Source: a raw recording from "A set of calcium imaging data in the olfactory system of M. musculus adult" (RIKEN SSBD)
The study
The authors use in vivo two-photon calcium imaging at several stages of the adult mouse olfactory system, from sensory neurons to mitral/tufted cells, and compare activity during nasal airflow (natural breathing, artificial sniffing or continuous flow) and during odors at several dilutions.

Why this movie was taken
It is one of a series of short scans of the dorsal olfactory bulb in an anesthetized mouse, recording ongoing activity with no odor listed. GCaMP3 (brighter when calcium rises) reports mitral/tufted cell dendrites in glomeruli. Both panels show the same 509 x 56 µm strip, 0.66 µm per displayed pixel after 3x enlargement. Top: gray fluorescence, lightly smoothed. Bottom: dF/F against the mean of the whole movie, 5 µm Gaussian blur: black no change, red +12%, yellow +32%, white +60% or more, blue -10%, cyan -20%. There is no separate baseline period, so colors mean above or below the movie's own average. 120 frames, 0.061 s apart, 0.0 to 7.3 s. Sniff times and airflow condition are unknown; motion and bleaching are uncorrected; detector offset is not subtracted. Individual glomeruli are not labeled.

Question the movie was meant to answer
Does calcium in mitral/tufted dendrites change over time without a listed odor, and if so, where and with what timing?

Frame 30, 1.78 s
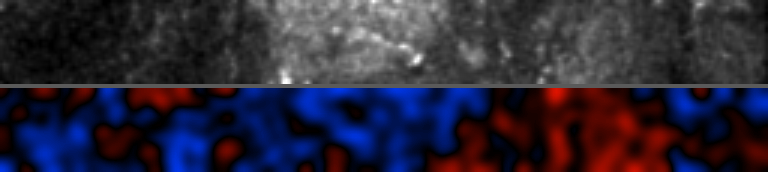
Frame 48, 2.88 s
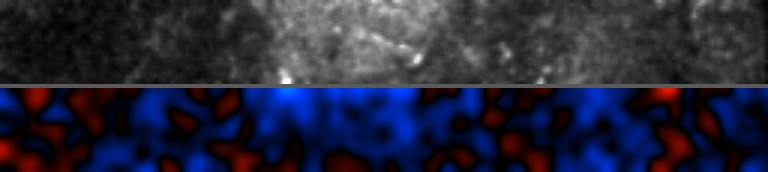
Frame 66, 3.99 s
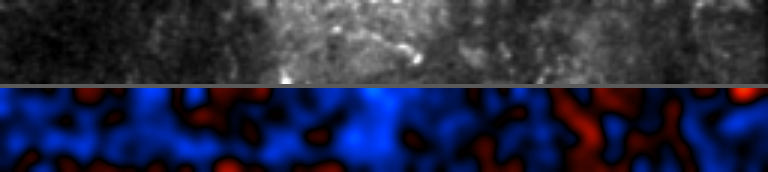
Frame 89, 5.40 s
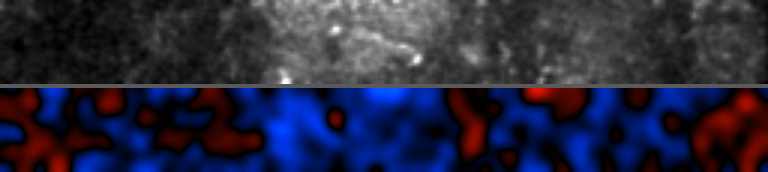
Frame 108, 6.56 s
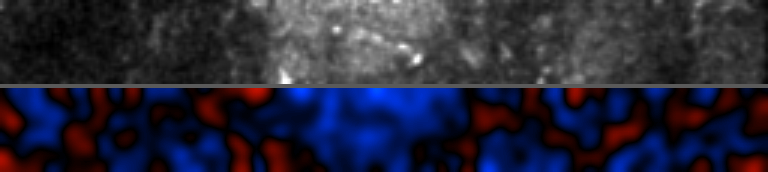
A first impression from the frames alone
Patch behaves like a two-level system with episode onsets about 3 s apart. Seen in the kymograph: the sampled patch line changes from low to high within a few frames near 0.9, 4.0 and 7.15 s. Much of the patch stays on one side of its mean between switches, apart from a small rise near 5.15 s. Known: mitral cells in bulb slices show slow depolarizations of glomerular origin at about 0.3 per second (PMC5776129). Inference: a locally generated glomerular up state may be appearing in vivo. Only three onsets were caught and the last is cut off by the end of the scan, so periodicity is weakly supported.

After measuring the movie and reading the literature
Slow, local activity episodes in one dim glomerulus
With no odor listed, one dim, glomerulus-sized patch of olfactory bulb dendrites brightened four times in 7.3 seconds while its bright neighbor followed a faster, breathing-like rhythm, but the recording does not show two fixed activity levels or a 3-second clock.

Not settled first: whether this patch has two states, whether it repeats every 3 s, and what drives it cannot be tested from 7.3 s without a breathing trace, a calcium-independent channel or pharmacology. The tests that could be run do not support a period and cannot separate two states from random transients.

In the olfactory bulb, the mitral and tufted dendrites of one glomerulus share input and often act together. Here the bright central area flickers at 2.72 Hz, probably breathing or imposed airflow, though none was recorded in the files. A dim patch about 170 um to its right behaves differently: it brightens in slow episodes with almost none of that rhythm.

The episodes are real: 4 rises in 1 patch, 3 sharp and 1 smaller, all with similar maps. They are present in the gray values, and the trace from one half of the strip predicts the patch in the other half but little to its left. Lateral motion is tiny, and surrounding texture is unchanged. Texture inside the patch does change, which unequal calcium rises or a local axial shift could cause.

The two-level reading goes too far. The histogram is double-humped, but only about a dozen samples are independent; thinning removes the effect, and both simulated random transients and simulated switching give it once smoothed by the indicator. The high phase is uneven, with fluctuations shared by both halves (r=0.79). Coloring against the movie's mean makes any slow wave look two-state. The 3 s spacing holds for 2 intervals only if the rise at 5.03 s is ignored; with it the intervals are 3.13, 1.07 and 2.10 s.

Strong slow episodes appear in 1 of 2 other testable movies: two regions of movie 26, with late peaks 1.7 and about 1.05 s apart, and none in movie 15 by the same rule. This supports irregular local episodes in some strips, not a general clock.

The cause is untested. A glomerular up state is possible; slice mitral cells burst at 0.3 per second. But the right-hand region partly joins in 2 of 4 episodes, so shared sensory or centrifugal drive stays open, and one study saw such transients only with deep breaths. Nerve block sparing bulb firing shows that a non-sensory source exists in general.

The nearest paper opened, PMC8059884, already shows spontaneous transients in mitral/tufted glomerular dendrites without odor. The likely source paper was not accessible and may plot these traces. What remains is one clean example of two nearby regions with very different ongoing dynamics, of modest interest.

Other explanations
1) Two-level glomerular up state, about 10%. For: episodes near 1 s; slice burst rate 0.3/s. Against: uneven high phase, intervals 3.13, 1.07, 2.10 s, slice events rise in about 750 ms (voltage, so not directly comparable). The level test cannot separate it.
2) Slow sensory or centrifugal drive on a subset of glomeruli (stray odor, deep breath, airflow), about 14%. For: the right region joins in 2 of 4 episodes; correlation 0.50 at zero lag; PMC3578271. Against: no matching event in the bright glomerulus (+2.3, -1.7, -1.2, -1.4%). Onset phases 120, 233, 102 degrees, n=3, uninformative. No breathing trace, so not excluded.
3) Focus or vascular change, about 5%. Against: mean and texture outside unchanged (0.7-1.6%; bright texture high/low 0.987 versus 0.989 within), fast rises, tiny lateral shift. For: patch texture high/low r 0.914 falls below high/high 0.961 and low/low 0.950, and contrast rises 24% against mean 15%. Unequal calcium rises inside the patch would do this too; a local axial shift is not strictly excluded without a second channel.
4) Noise, bleaching or display, under 1%: halves agree (r=0.91), gray panel shows it, changes go both ways.

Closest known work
NEAREST: PMC8059884 (passages read). Fig. 6F is described as showing spontaneously occurring transients in a glomerulus without odor, in glutamate and calcium signals on mitral/tufted dendrites in vivo. Same: phenomenon and compartment. Differs: indicators; no two-level or 3 s claim. Left as new: only one example of a slow patch about 170 um (center to center) from a strongly 2.72 Hz-locked glomerulus.
PMC6597857 (passages read): single-cell baselines fluctuate over a trial; clean-air responses in only some cells. Differs: 0.25 Hz artificial inhalation.
PMC13116878 (passages read): glomerulus-specific basal activity with ongoing calcium fluctuations (Fig. S3). Differs: awake, mixed cells; anesthesia reduced activity.
PMC5776129 (passages read): slice mitral cells, 0.3 +/- 0.1 Hz bursts with long-lasting depolarizations; the first reader's number is right. Differs: slice, voltage.
PMC3578271 (passages read): contrary report, no spontaneous neuropil transients except with deep breaths; dye, ketamine/xylazine.
PMC4254087 (passages read): rat mitral bursts over 100 s, asynchronous between neighbors; cites mitral membrane bistability (Heyward 2001, PMC6762867, not available).
PMC7244196 (passages read): glomerulus-specific infra-slow rhythms in the accessory bulb, awake.
PMC3166066 (passages read): nerve block leaves rat bulb spontaneous firing.
PMC8127944 (passages read): odor plumes; nothing closer.
PMC6772924: not available.

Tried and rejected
Two-Gaussian fit on all frames: positive, but autocorrelated and matched by simulated random transients. Linear detrending gave -1.9, but made simulated true switching negative too, so discarded. Surrogate p=0.013 shows a non-Gaussian trace, not two states; three movie 26 regions also pass. Autocorrelation peak near 3.1 s (0.65) rests on about two cycles. Onset phase: n=3. Lead or lag to the right region: zero lag best, no propagation. First version counted three movie 26 regions; one failed half agreement. First boundary map used the patch's own trace; redone across halves. The same peak rule without the half check also fires in noisy dark columns (main, columns 40-80, r 0.53), so peaks alone were not counted. One script crashed midway and was rerun.

Processing: a single plane, no projection. The color map is relative to the movie's own mean, which paints any slow wave as two colors and makes it look two-state. The one-column kymograph spreads one time course over the picture. The 5 um blur cannot join the whole 70 um patch. The 7.3 s excerpt sets the apparent spacing and hides the first onset and last offset. Detector offset is unsubtracted, so percentages are not absolute. Any frame averaging before the 0.061 s sampling is unknown. None of these would create the local rises in gray values.

